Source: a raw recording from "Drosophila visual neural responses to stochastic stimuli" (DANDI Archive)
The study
The authors image neurons of the motion-detection circuit in the optic lobe of living fruit flies shown visual stimuli. They alter ion channel expression in single cell types to ask how input timing sets the speed tuning of motion detection. T4 (light edges) and T5 (dark edges) are direction-selective; T4 is excited by Mi1 and Tm3 and inhibited by Mi4 and CT1.

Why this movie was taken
It is one of many recordings, not chosen for its content. By its label (T4T5_GC6f_Mi1) it is a genetic control: Mi1 driver, no manipulation; female fly. T4 and T5 express GCaMP6f, brighter when calcium rises; two-photon, 930 nm. Left: fluorescence, fixed contrast. Right: dF/F against each pixel's 25th percentile in this clip, -31.7% (black) to +375.3% (white), dim pixels damped. Clip 0 to 59.69 s, 195 frames, each averaging 4 raw frames (about 0.31 s) at a stated 13 Hz (another header says 3 Hz, taken as an error). It covers raw frames 1-780 of 12762. Scale and stimulus times are not stored. Frames appear already motion-corrected, so black margins or jumps may occur; horizontal stripes or uniform flicker are probably stray stimulus light. Orientation may be rotated or mirrored.

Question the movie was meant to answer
Does T4/T5 calcium fluorescence change during this part of the session in a control fly, and if so where and when?

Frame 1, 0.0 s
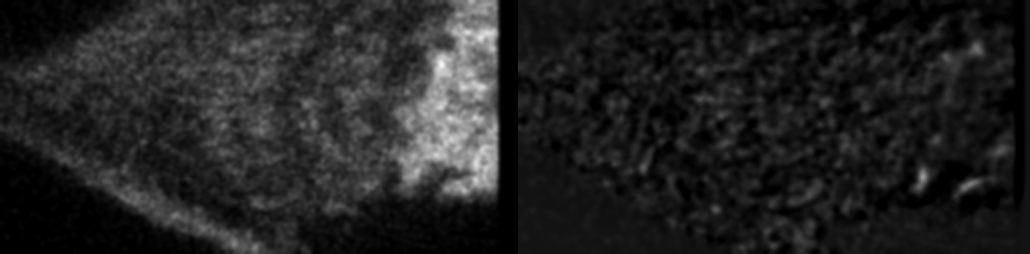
T4 and T5 neurons are the first direction-selective cells in the fly's motion pathway, and here they carry GCaMP6f, so fluorescence reports their calcium. In other work, T4 dendrites in the medulla compare fast excitation from Mi1 and Tm3 with inhibition from Mi4 and CT1 arriving from neighbouring points in visual space, while T5 does the equivalent for dark edges in the lobula. Both send axons to four lobula plate layers, each tuned to one direction. The study alters ion channels in single input types to ask how input timing sets speed tuning. This control carries the Mi1 driver with no manipulation, so Mi1 timing should be normal.

The broad, dim, finely textured wedge is probably neuropil packed with T4/T5 processes, most likely lobula plate terminals. The much brighter, ragged-edged mass beside it holds more indicator or more resting calcium; it could be a denser arbor region or a cluster of cell bodies, which this frame cannot settle. The population looks near rest: dF/F is low and grainy throughout the wedge, with no layer or column standing out. A few small raised spots lie along the bright mass's margin, where slight tissue movement could mimic calcium rises.

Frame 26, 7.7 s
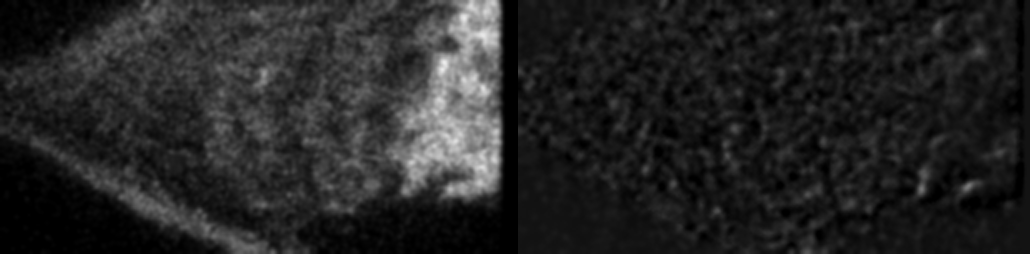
The T4/T5 population stays close to rest for these first 7.7 s: no layer or column of the neuropil brightens together, and the dF/F grain reshuffles from frame to frame as noise does. One small point in the wedge looks brighter at 7.7 s, but without a lasting rise it does not count as a response.

In other work, T4 and T5 stay quiet under static or uniform light because their inputs drive them past threshold only when excitation and inhibition arrive in the right order. Silence here therefore probably means no effective motion stimulus was present, though stimulus times are missing and averaging over 0.31 s could dilute very brief signals.

The raised spots on the bright mass's margin keep their places and fade over several seconds. GCaMP6f transients usually decay within about a second, so slow tissue drift across this steep edge explains them better than calcium entry, although sustained local activity remains possible.

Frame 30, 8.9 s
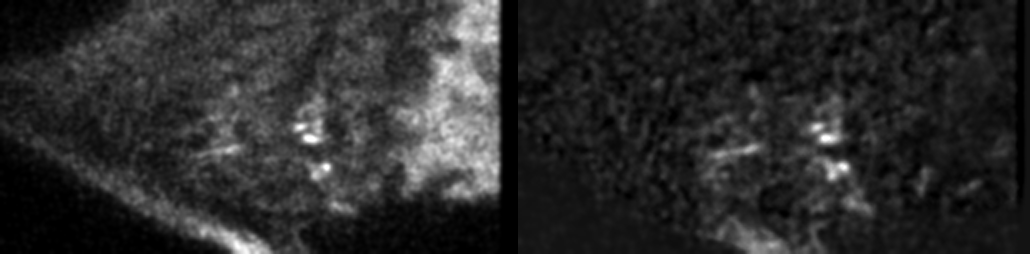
A local group of T4/T5 neurons has now left rest, the first convincing calcium response in the clip. A faint patch rises at 8.3 s in the lower wedge and sharpens into bright puncta by 8.6 s. By 8.9 s the puncta higher up have caught up while the first group no longer grows. Thin processes farther from the bright mass and the end of the band along the lower border also brighten. The rest of the wedge stays quiet, so tissue movement or stray light is unlikely.

Because T4/T5 arbors map visual space, this staggered onset would fit an edge crossing neighbouring receptive fields, though spontaneous activity or differing latencies are possible. The puncta are probably axon terminals and the streaks connecting neurites; their separation may reflect different lobula plate layers. The border band could be a dendritic layer of the same cells. The bright mass barely responds, which leans toward cell bodies without proving it.

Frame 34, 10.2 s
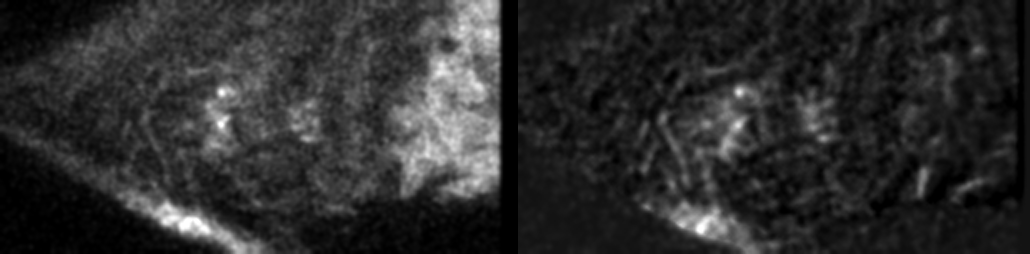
The calcium response is moving through the T4/T5 array, with new cells joining as earlier ones recover. In the terminal patch nearer the bright mass, the lowest puncta fade between 8.9 and 9.5 s, and the upper ones dim by 10.2 s. In the farther patch, activity grows from a streak into a column of puncta that extends upward. Along the border band, the peak shifts steadily toward the wedge's tip.

This ordered handover strengthens the case for an edge or bar crossing neighbouring receptive fields, since spontaneous activity would not be expected to advance together in separate arbors. Fine, roughly parallel processes between band and wedge also brighten by 10.2 s, as axons linking retinotopic dendrites to lobula plate terminals would. That supports the band as a dendritic layer, probably of the same cells. The two patches may be different direction layers, but their offset timing could also reflect arbor geometry or response latency. The stimulus itself remains unrecorded.

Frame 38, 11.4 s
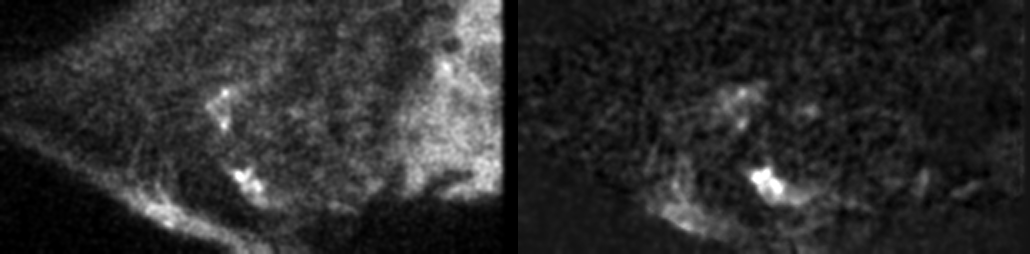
A second, separate group of T4/T5 processes is now activated as the first wave dies away. A compact cluster low in the wedge, silent at 10.8 s, appears at 11.1 s and by 11.4 s outshines everything else, with a weaker tail toward the bright mass. Its abrupt, local rise is probably strong calcium entry into neighbouring terminals. The patch nearer the bright mass has mostly faded, the farther one keeps only its upper puncta, and the border band weakens as its peak edges on toward the wedge's tip.

The cluster sits at the base of the same curved layer that holds the farther patch, below the point where the first wave entered that layer. It therefore probably belongs to the same direction layer and answers a new edge, or another part of the stimulus, rather than continuing the first advance; spontaneous activity remains possible. No strong dendritic partner appears, perhaps because it lies outside this plane.

The fine neurites nearly vanish at 10.5 s and return at 10.8 s, together with the margin spots, so small tissue shifts may explain part of their brightening.

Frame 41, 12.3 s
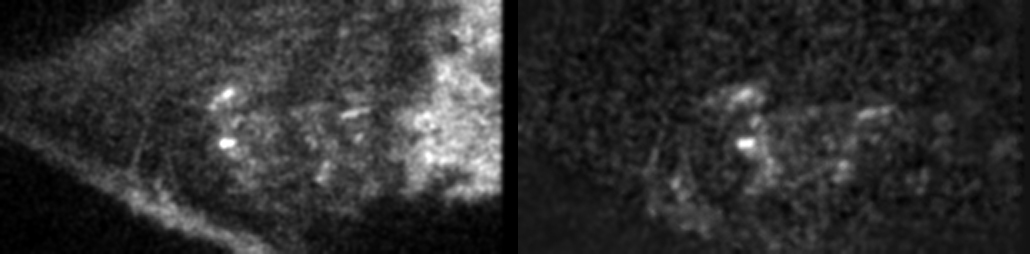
The second T4/T5 response also travels. In the cluster at the base of the farther patch's layer, the lowest terminals fade while puncta progressively higher light up, until one compact bright spot remains at 12.3 s. This takes about 0.9 s, heads the same way as the farther patch's earlier advance, and ends near the level where that first wave entered the layer. A second edge sweeping across neighbouring receptive fields therefore looks more likely than a stationary burst. Each terminal's calcium probably rises as the edge crosses its field, then is cleared.

The farther patch's upper puncta brighten again at 11.7–12.0 s before dimming, so some cells there are driven a second time. At 11.7 s a fine neurite rising from the border band bends toward this patch, supporting an axonal link. Margin changes warn that a small tissue shift may have helped reveal it.

The border band keeps weakening, while a short process and a few puncta nearer the bright mass begin to rise, perhaps terminals in other layers.

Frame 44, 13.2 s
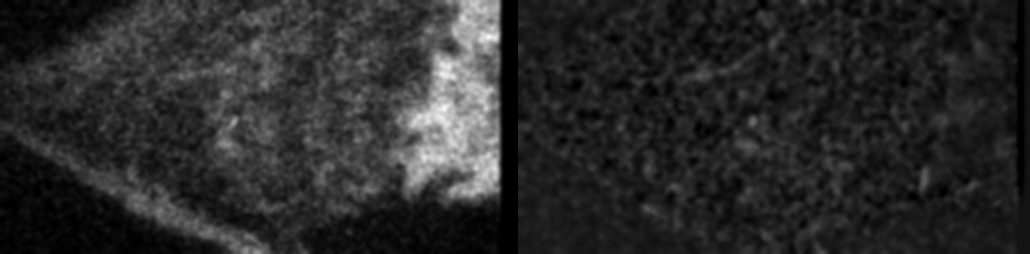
The T4/T5 population in the wedge is returning to rest, with no new terminals taking over. The bright spot left from the second wave loses most of its signal by 12.6 s, as do the farther patch's upper puncta. The border band and its fine neurites follow, and by 13.2 s only weak traces remain. Earlier groups handed activity on to neighbours, whereas separate arbors now fade together. This probably means the moving edge has left their receptive fields or the stimulus has ended, so calcium is being pumped out faster than it enters. A fall within about 0.6 s fits GCaMP6f decay, although tissue movement blurs 12.9 s and may exaggerate it. The short process nearer the bright mass nearly vanishes by 12.6 s, so its rise was brief.

One small round site inside the bright mass does the opposite. It steps up by about 50% at 12.3 s and stays raised through 13.2 s while the rest of the mass changes little. It could be slow calcium entry in one cell body, set off as the terminals finish responding, but a bright structure entering the plane would look similar.

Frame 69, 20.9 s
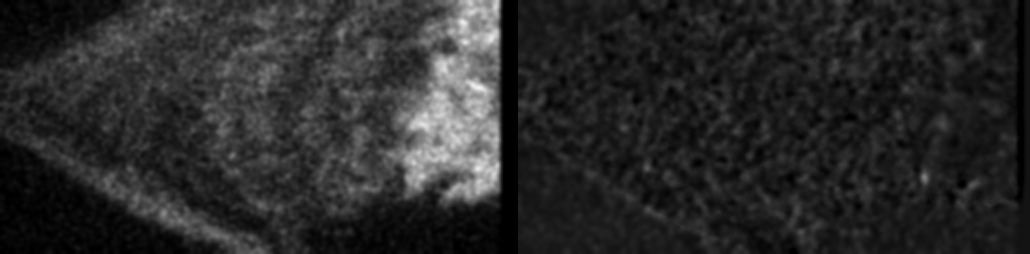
The T4/T5 terminals are back at rest and show no response up to 20.9 s. The terminal patches, the low cluster and the border band all stay at noise level, and the faint line noted at 13.2 s is gone. The band and the wedge's layered texture remain in view, so a lasting loss of focus is less likely to explain the earlier drop, and true calcium recovery fits better. The silence probably means no effective motion crossed these receptive fields.

The small round site inside the bright mass is the exception. It keeps climbing to about double its resting fluorescence by 14.8 s, peaks near 16.6 s, and has fallen back to about 40–50% above rest by 20–21 s. Its course does not follow the tissue's sideways shifts, so in-plane movement is an unlikely cause. A change this slow, lasting many seconds in one compact spot, would fit calcium in a cell body better than in a terminal, although a bright structure drifting through the plane cannot be excluded. The bright strip at the mass's outer edge at 17.2 s is a motion-correction margin, not calcium.

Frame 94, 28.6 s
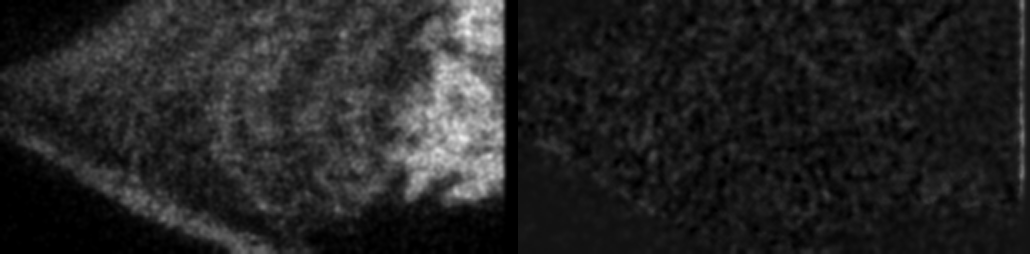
A small group of T4/T5 processes fires once in this interval, then falls silent. Calcium rises at 22.8 s in one compact site low in the wedge and in a weaker curved patch near the bright mass. The curved patch peaks at 23.1 s, the compact site about 0.3 s later, and both are back at rest by about 24.3 s, as a brief calcium entry and GCaMP6f decay would give. The surrounding tissue stays at noise level, so movement is an unlikely cause.

The compact site lies at the base of the farther patch's layer, and the curved patch at the base of the layer beside the bright mass. The layer between them and the border band stay quiet. Terminals of two direction layers are therefore probably driven by one brief stimulus, with dendrites outside this plane. Neither site hands its activity up its layer, so no travel direction can be read.

Three other unmanipulated flies also respond 21–23.5 s into their recordings, which makes a shared stimulus much likelier than spontaneous firing. The small spot in the bright mass sinks to baseline by about 26 s.

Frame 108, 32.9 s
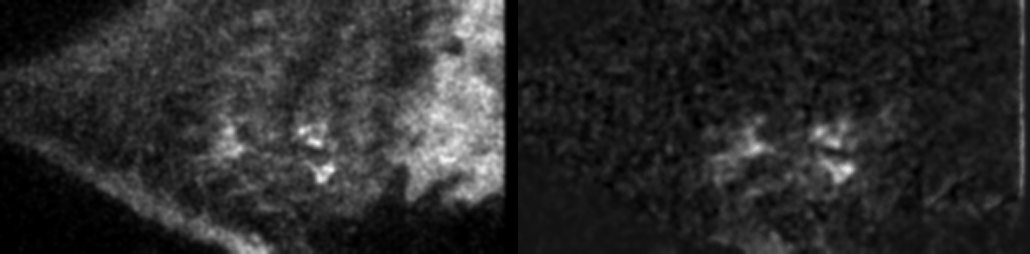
T4/T5 neurons respond again after more than 8 s of silence. The neuropil stays at noise level through 32.3 s, the lower terminals are faintly raised at 32.6 s, and by 32.9 s calcium is high in two separate patches in the lower wedge. The nearer patch to the bright mass contains two or three compact puncta, and the farther one has a branched focus with a diffuse tail. An onset within about 0.6 s fits rapid calcium entry into terminals. The puncta also stand out in raw fluorescence while the upper wedge stays quiet, so movement is unlikely.

The layout resembles the first bout near 8.9 s: paired patches, with a weaker rise at the end of the border band and faint streaks between. This probably means a similar set of cells, including dendrites in the band, has been recruited again by motion through the same visual region. Three other control flies also begin to respond 32.6–35 s into their recordings, as they did in the two earlier response windows. A common visual stimulus therefore explains the timing better than spontaneous activity, even though the gaps here are uneven.

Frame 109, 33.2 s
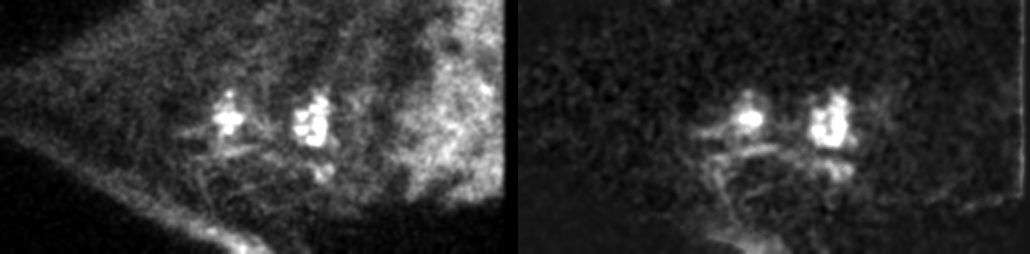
The T4/T5 response strengthens sharply and moves on within about 0.3 s. In the patch nearer the bright mass, the lowest puncta hold roughly steady while the upper ones swell and new ones join them, forming a compact ring-like cluster. In the farther patch, the strongest signal shifts from the branched focus to a bright terminal just above it, leaving the older site as a weaker streak. Both patches therefore advance away from the border band, the direction seen in the first bout. That makes a moving edge handing excitation between neighbouring receptive fields more likely than a random burst, and supports reuse of a similar pathway.

The end of the border band also brightens, and a thin process curves from near it toward the farther patch, as an axon joining dendrites to terminals would. The bright mass's margin changes too, so a slight tissue shift may help reveal the neurites, but it would hardly explain such large rises in the terminals.

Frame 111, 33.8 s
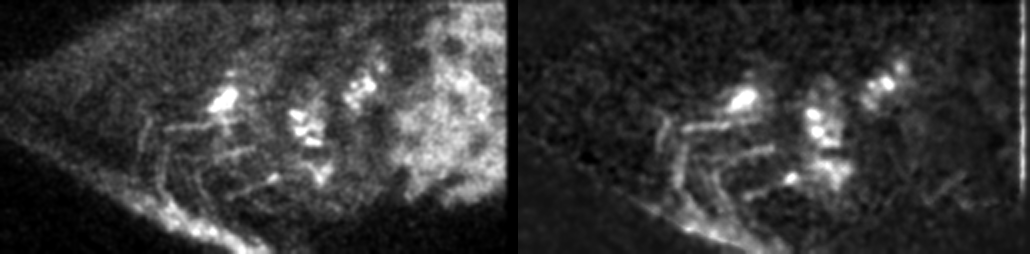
The T4/T5 response is spreading to new cells while the first ones begin to recover. A third terminal patch, barely detectable at 33.2 s, lights up between the existing two and the bright mass by 33.5 s, then resolves into a slanting chain of puncta. The middle patch, until now the one nearest the bright mass, holds through 33.5 s, then loses its top while its lowest puncta, which had been dimming, brighten again at 33.8 s. Within this layer activity has thus stopped climbing and begun to shift back down, whereas the farther patch keeps advancing away from the border band.

The band's activity spreads toward the wedge's tip, as in the first bout, and neurites rising from it brighten in roughly the same order. One turns sharply into the wedge toward the farther patch, the best evidence yet for axons joining band dendrites to terminals. Slight movement may sharpen these neurites, but would hardly create the third patch.

The three patches lie on three of the four faint arcs of the neuropil, so they are probably separate lobula plate layers. Since each layer prefers one direction, the stimulus may contain more than one direction or an oblique one.

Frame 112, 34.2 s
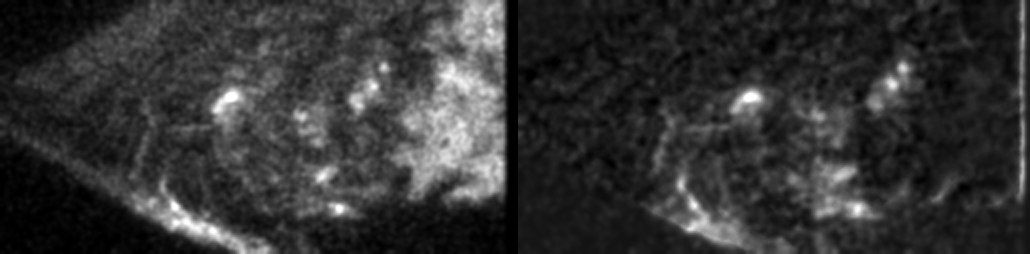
The T4/T5 response is now handing over: many of the cells active a moment ago recover while a few new ones start. The middle patch loses most of its calcium signal within about 0.3 s, and the two neurites that end nearest it almost vanish. The farther patch and the slanting chain near the bright mass stay strong. Neurites nearer the wedge's tip outlast the others, and the border band stays active, consistent with excitation moving along the array toward the tip.

Low in the wedge, a bright punctum appears where there was little signal at 33.8 s, just below the short patch formed by the middle layer's lowest puncta, which is itself beginning to dim. Both lie on the middle patch's own layer, so its activity now runs downward, from the upper cluster through the short patch to the base. This is opposite to the climb this layer made at 33 s. It may mean a second edge moving the other way, or terminals of an overlapping layer with another preference.

The bright mass also changes outline, so a small tissue shift may exaggerate the neurites' disappearance.

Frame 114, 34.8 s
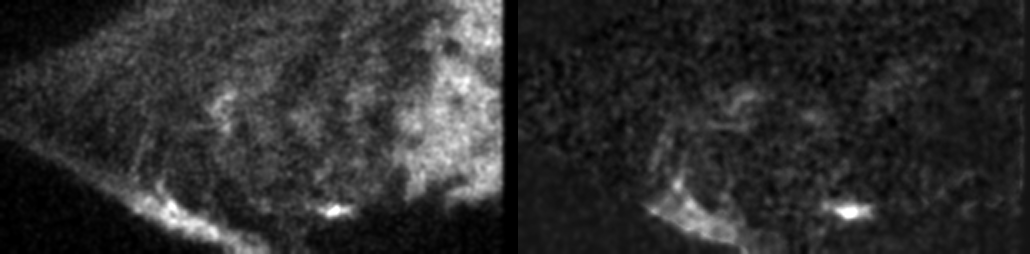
The T4/T5 response narrows to one group of terminals while most of the others recover. The punctum that appeared at the base of the middle layer at 34.2 s becomes an intense, elongated cluster by 34.5 s, probably strong calcium entry into several adjoining terminals, and by 34.8 s it is slightly smaller but in the same place. The short patch just above it falls as the cluster rises, completing a handover down this layer that took about 1 s from the upper cluster. The slanting chain near the bright mass collapses within about 0.3 s, and the farther patch takes about 0.6 s to become a faint streak. The selective rise of one cluster rules out tissue movement as the sole cause.

The late low cluster of the first bout was a different group: it lay at the base of the farther patch's layer and moved upward. These terminals sit in another layer and end a downward sequence, so a second edge of another direction is plausible.

The border band stays active while its presumed terminals fade. Its dendrites may clear calcium more slowly or still be driven, or some may belong to cells whose terminals lie outside this plane.

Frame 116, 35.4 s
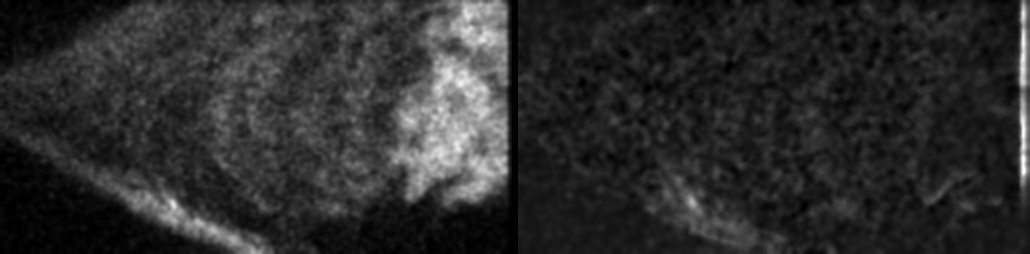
The T4/T5 terminals have returned to rest, ending this bout about 2.8 s after its first faint rise. The low cluster loses most of its signal by 35.1 s and is almost gone by 35.4 s, while the remnants in the farther and middle patches fade into noise. A fall this fast fits the end of calcium entry followed by clearance and GCaMP6f decay.

The cluster dies where it arose because it sits at the very base of its layer, with no terminals in this plane beyond it to take over. Coming at the end of the downward handover in that layer, its loss would fit an edge leaving the imaged receptive fields, though the stimulus stopping would look the same.

The border band now dims too, keeping a weak rise and one streak. This favours slower calcium clearance in its presumed dendrites over continued strong drive. The tissue shifts during the fall, producing the bright outer strip and the line at the bright mass's margin, and may exaggerate the loss of fine neurites. The neuropil's layers remain visible, so focus loss alone is unlikely.

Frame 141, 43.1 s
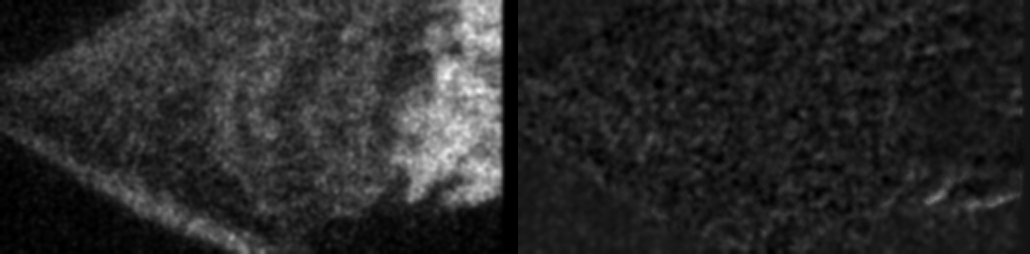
The T4/T5 population finishes recovering and then stays at rest through 43.1 s. The border band, the last active site, loses its diffuse calcium signal by 36.6 s, leaving only a thin line along its edge that slight tissue movement would explain. The band therefore recovers within about 1.2 s of the terminals falling silent, which fits slower calcium clearance in its presumed dendrites, though a brief continuation of weak input is also possible.

No terminal patch, column or neurite rises above noise in the moments sampled afterwards, and the neuropil's layers stay visible, so lasting focus loss is unlikely. The silence probably means no effective motion crosses these receptive fields, although a response shorter than about a second could be missed.

The lines along the bright mass's lower margin return at 36.6 and 43.1 s, when the tissue's side-to-side position differs, and nearly vanish at 39.4 s. This supports movement there rather than calcium entry.

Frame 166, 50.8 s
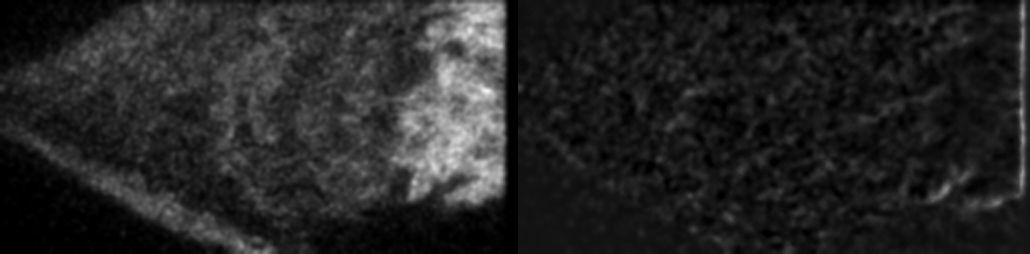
A small group of T4/T5 terminals responds in this interval, weakly but with clear order. At 45.2–45.5 s calcium rises in the middle patch, the one first active beside the bright mass in the earlier bouts; by 46.2 s the peak has moved to the lowest puncta of that layer, and at 46.5 s it spreads to the layer's base before fading by about 47 s. Raw fluorescence rises in the same order, far above its frame-to-frame noise, and the peak travels about one patch length while the tissue shifts only slightly. This is calcium activity rather than movement.

Activity runs downward, toward the edge of the neuropil, as this layer did late in the second large bout and opposite to its rises near 8–9 s. The farther patch, the border band and the neurites stay at baseline, so probably only cells tuned to this motion are driven, with dendrites outside this plane.

Response onsets now lie roughly 10–14 s apart, and three other control flies respond within a few seconds of each, including this one. Repeated visual stimulation therefore fits better than spontaneous activity. The faint line at 50.8 s may be a neurite brought into focus.

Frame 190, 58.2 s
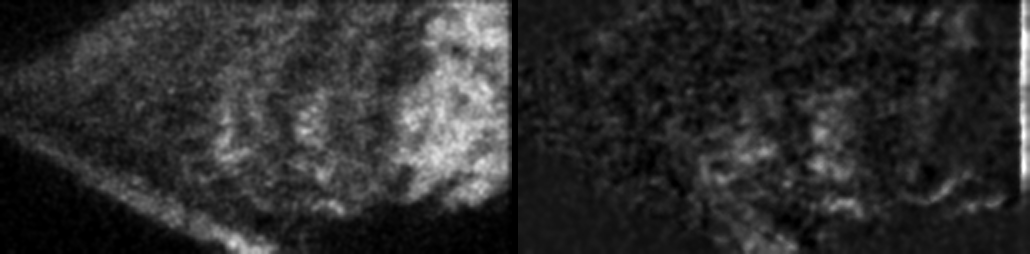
The T4/T5 population responds strongly again, about 11 s after the weak wave near 46 s. Terminals are at noise level through 57.2 s. At 57.5 s a diffuse rise appears at the lower end of the middle layer, and by 57.8 s it has sharpened into two compact groups, one of them at the layer's base. By 58.2 s these dim as the puncta above them join to form a column, and the farther patch and the border band's lower end begin to rise. Activity therefore climbs the middle layer and then reaches other cells, as in the first bout. The puncta also show in raw fluorescence while the upper wedge stays quiet, so the sideways tissue shift, which widens the bright outer strip, cannot be the main cause.

The layout resembles the first and third responses, probably the same region of visual space recruited again. Onsets near 8.3, 22.8, 32.6, 45.2 and 57.5 s average about 12 s apart, with strong responses alternating with weak ones, and three other control flies respond in the same windows. A repeating set of stimuli, of which only some drive these cells well, explains this best, though stimulus times are missing.

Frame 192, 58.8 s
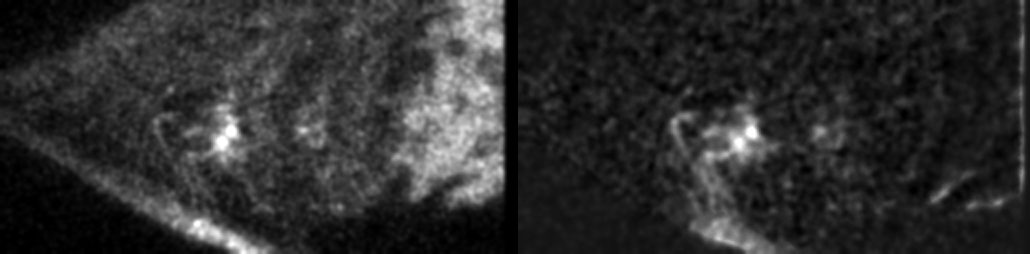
The T4/T5 response concentrates in one layer-like site while its partners recover. In the farther patch, calcium climbs steeply from a weak streak at 58.2 s to a compact cluster at 58.5 s, then two intense puncta at 58.8 s, probably strong calcium entry into neighbouring terminals. The column nearer the bright mass shrinks to its upper puncta and weakens, and the low group is almost gone.

The border band brightens and its activity extends toward the wedge's tip. A neurite rising from it turns sharply into the farther patch by 58.5 s, and by 58.8 s a second, hooked one nearer the tip has joined. This repeats the recruitment order of the earlier large bouts, so presumed dendrites, axons and terminals seem to be handed excitation in sequence, as a moving edge would do. The hooked neurite has no strong terminal yet; it may lag or end outside this plane.

Sideways tissue movement continues and may sharpen fine neurites, but cannot explain one patch surging while its neighbours fade.

